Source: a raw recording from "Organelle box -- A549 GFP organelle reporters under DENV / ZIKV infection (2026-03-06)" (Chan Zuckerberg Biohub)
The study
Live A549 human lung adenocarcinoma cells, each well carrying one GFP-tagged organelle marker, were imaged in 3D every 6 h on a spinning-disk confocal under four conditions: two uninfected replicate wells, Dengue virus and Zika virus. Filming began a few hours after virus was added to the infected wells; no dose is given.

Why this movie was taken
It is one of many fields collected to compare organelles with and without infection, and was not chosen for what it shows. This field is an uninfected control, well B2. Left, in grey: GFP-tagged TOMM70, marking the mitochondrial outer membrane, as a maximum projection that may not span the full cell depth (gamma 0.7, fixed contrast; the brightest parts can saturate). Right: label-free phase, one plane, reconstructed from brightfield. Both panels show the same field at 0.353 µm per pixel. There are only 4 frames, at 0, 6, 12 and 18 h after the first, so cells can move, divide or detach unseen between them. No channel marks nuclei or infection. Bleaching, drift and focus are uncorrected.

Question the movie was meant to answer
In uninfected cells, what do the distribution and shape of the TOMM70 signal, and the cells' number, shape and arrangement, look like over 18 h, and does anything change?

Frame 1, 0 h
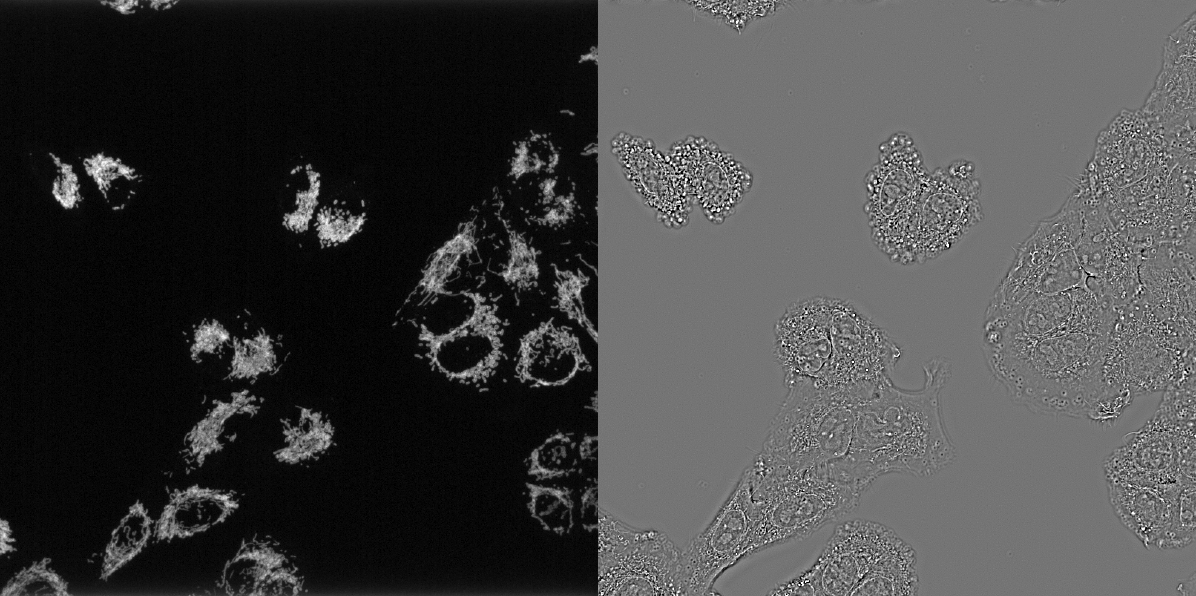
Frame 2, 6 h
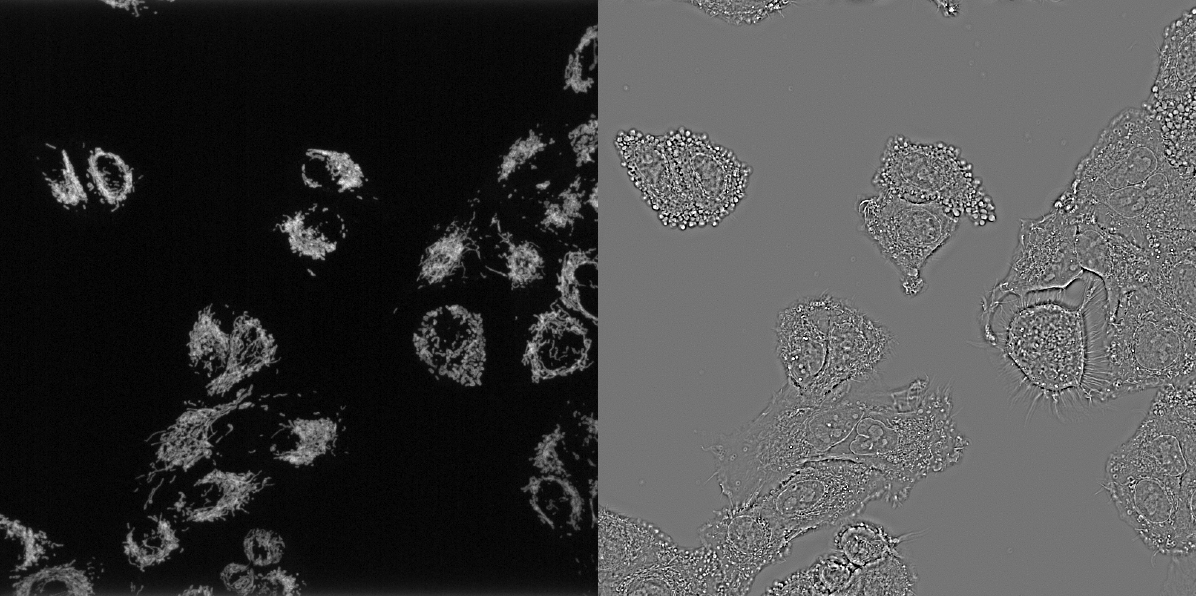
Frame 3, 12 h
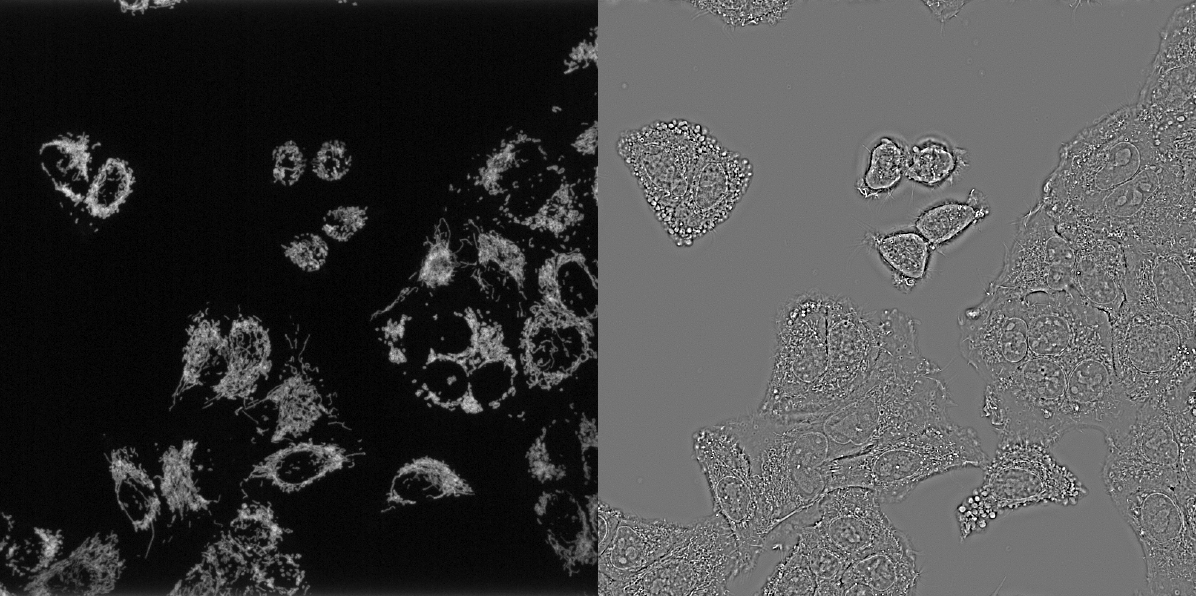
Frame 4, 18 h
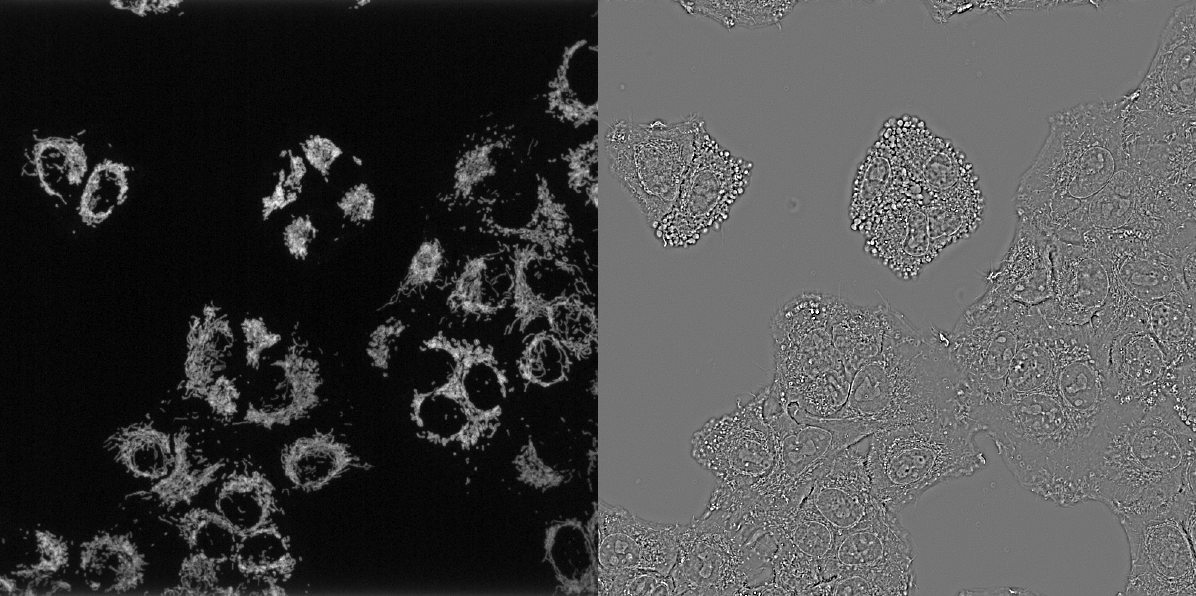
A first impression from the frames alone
A probably binucleate cell rounds for division and is replaced by a lasting four-nucleus cluster without visible cleavage. Seen: two nuclear spaces at 0 h share one mitochondrial field. At 6 h there is one rounded, fibre-tethered body. At 12 and 18 h four nuclei of unequal size sit at that site with no clear membrane between them. Known: plain cytokinesis failure in a binucleate cell on a bipolar spindle should leave two nuclei, whereas multipolar division can give more, unequal nuclei. Inference: a multipolar mitosis with failed or partial cleavage produced a viable multinucleate cell, in an uninfected well. This matters for the study because multinucleation in infected wells could be wrongly credited to virus.

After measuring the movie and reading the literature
Two-nucleus cell rounds, then shows four nuclei
In an uninfected culture, one lung cancer cell with two nuclei rounded up as if to divide and was followed by a lasting group of four nuclei with no continuous border traced between them, which suggests incomplete splitting, although no membrane or DNA marker was there to prove it.

The decisive tests could not be run: no DNA, tubulin or membrane marker, no z-stack, and 6 h between frames. The border tests that could be run came out mixed. This is 1 event, in 1 of 6 movies.

Binucleate cells can return to mitosis and, with doubled centrosomes, may divide in more than two directions (established knowledge; PMC3208627). Here an uninfected island-edge A549 cell has two nuclei in one mitochondrial field at 0 h. At 6 h the site holds one rounded body on retraction fibres, and at 12 and 18 h four nuclei, with neighbours in place. That is seen. Mitosis, descent and incomplete cleavage are inferred; the spindle is untested.

'Unequal' is only partly right: at 12 h three nuclei measure 164 to 168 µm² and one 108. 'Without visible cleavage' is also partly right. A least-cost path test finds both known borders below all 400 random paths (0.76 and 0.81). At 12 h the gaps among the three larger nuclei are at the 25th to 47th percentile, like interior. Against the reading, the gap beside the smaller nucleus is darker than all random paths in both frames (0.94, 0.99), and two other gaps fall to the 2nd and 1st percentile at 18 h. The dark line at the smaller nucleus fades beyond the contact, and apposed lobes elsewhere give a similar dark value (59 against 58), so nearly touching nuclear envelopes may explain it. Its mitochondria do lie apart. Four nuclei in one cell, or three plus one, are both open; complete division into packed cells keeps about 20%.

The large rounded body does not settle ploidy, because a cell with one nucleus was just as large. The maximum projection could merge overlapping cells into one mitochondrial field, and a single phase plane can miss a tilted membrane; neither would create four nuclear outlines twice.

None of five other movies shows the full sequence. One control field may, but its 12 h frame is missing. Nothing was counted in infected against control wells.

The record has no paper. The nearest published case is a chrysotile-treated lung carcinoma cell with several nuclei that divided four ways and refused into one (PMC4891019); spontaneous multipolar mitosis with cytokinesis failure is reported in MCF10A (PMC13325660). What is left is one unproven example in untreated A549. It is a reminder to count controls, since Zika is reported to raise multipolar spindles in HeLa (PMC5303270).

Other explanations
1. Partial cleavage, 3 + 1 (about 30%, inside the broad explanation): trinucleate cell beside a mononucleate sister with nucleus 1. For: dark line at the 1-2 contact in both frames, separate mitochondria, smaller nucleus. Against: the line fades beyond the contact and is at chance there at 18 h; apposed lobes in B2 field 7 also reach 59; outlines overlap at 18 h.
2. All four nuclei in one cell (about 35%, inside). For: no continuous border traced. Against: the gap 1-2 line.
3. Two binucleate daughters or another split (about 10%, inside). For: the 18 h dark paths at 3-4 and 2-4. Against: both gaps are at chance at 12 h.
4. Ordinary complete divisions with packed daughters, or two cells at 0 h (about 20%). For: one phase plane can miss tilted membranes; the 18 h paths. Against: one body at 6 h, interior-like 0 h gap (80-84), shared mitochondria.
5. Neighbours moved in or cells fused (about 5%). For: 6 h gaps. Against: neighbours still in place.
Artefact: GFP is a maximum projection, so overlapping cells could look like one mitochondrial field, and one-plane phase can hide a membrane. Neither creates four nuclear outlines in two frames.

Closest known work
PMC4891019 (opened, passages): nearest. Time-lapse of chrysotile-treated LC-HK2 lung carcinoma cells: a multinucleated cell entered multipolar mitosis, divided into four daughters that fused before cytokinesis and gave one multinucleated cell (Figure 3C caption). Same: sequence and outcome. Differs: fibre-treated, another line, frequent imaging. Left as new: only that a similar sequence appears once in an untreated A549 well, without the markers to prove it.
PMC5355243 (opened, passages): binucleate daughters from failed cytokinesis of mono- and binucleate cells and from incomplete multipolar mitosis, under asbestos; binucleation in 0.92% of divisions of untreated mononucleate HBEC.
PMC13325660 (opened, passages): spontaneous tripolar mitosis in MCF10A (multipolar rate about 1-2%), high survival, cytokinesis failure, polyploid progeny.
PMC3208627 (opened, passages): 86-91% of cytochalasin-B-induced binucleate HCT116, H1299 and HeLa cells enter mitosis; multipolar mitosis of tetraploid cells depends on p53.
PMC2464777 (opened, passages): about 5% multipolar metaphases in control HK2 cells.
PMC5303270 (opened, passages): Zika raises multipolar spindles in HeLa and CHME-5; the abstract reports similar phenotypes with dengue in HeLa.
PMC6721694, PMC9957731 (search openings only): multipolar division of polyploid cells; multipolar endomitosis.

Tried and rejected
Rounded-cell size as a ploidy test: rejected, since a cell with one nucleus at 0 h was as large when round (452 against 445 µm²). Spindle geometry from the mitochondria-free region at 6 h: not readable. Contrast-boosted GFP for cytoplasmic borders: no useful signal. Single-profile border test: does not separate, as a known border reads 94 and a same-cell gap 59. Path test: detects 2 of 2 known borders at 12 h, but had no known border as a positive control at 18 h, so the 18 h results are weaker. Counting outcomes of all rounded cells: overviews of three movies were made but not scored. Searches for spontaneous A549 cases: no direct match in the hits. Checks failed on an integer error.

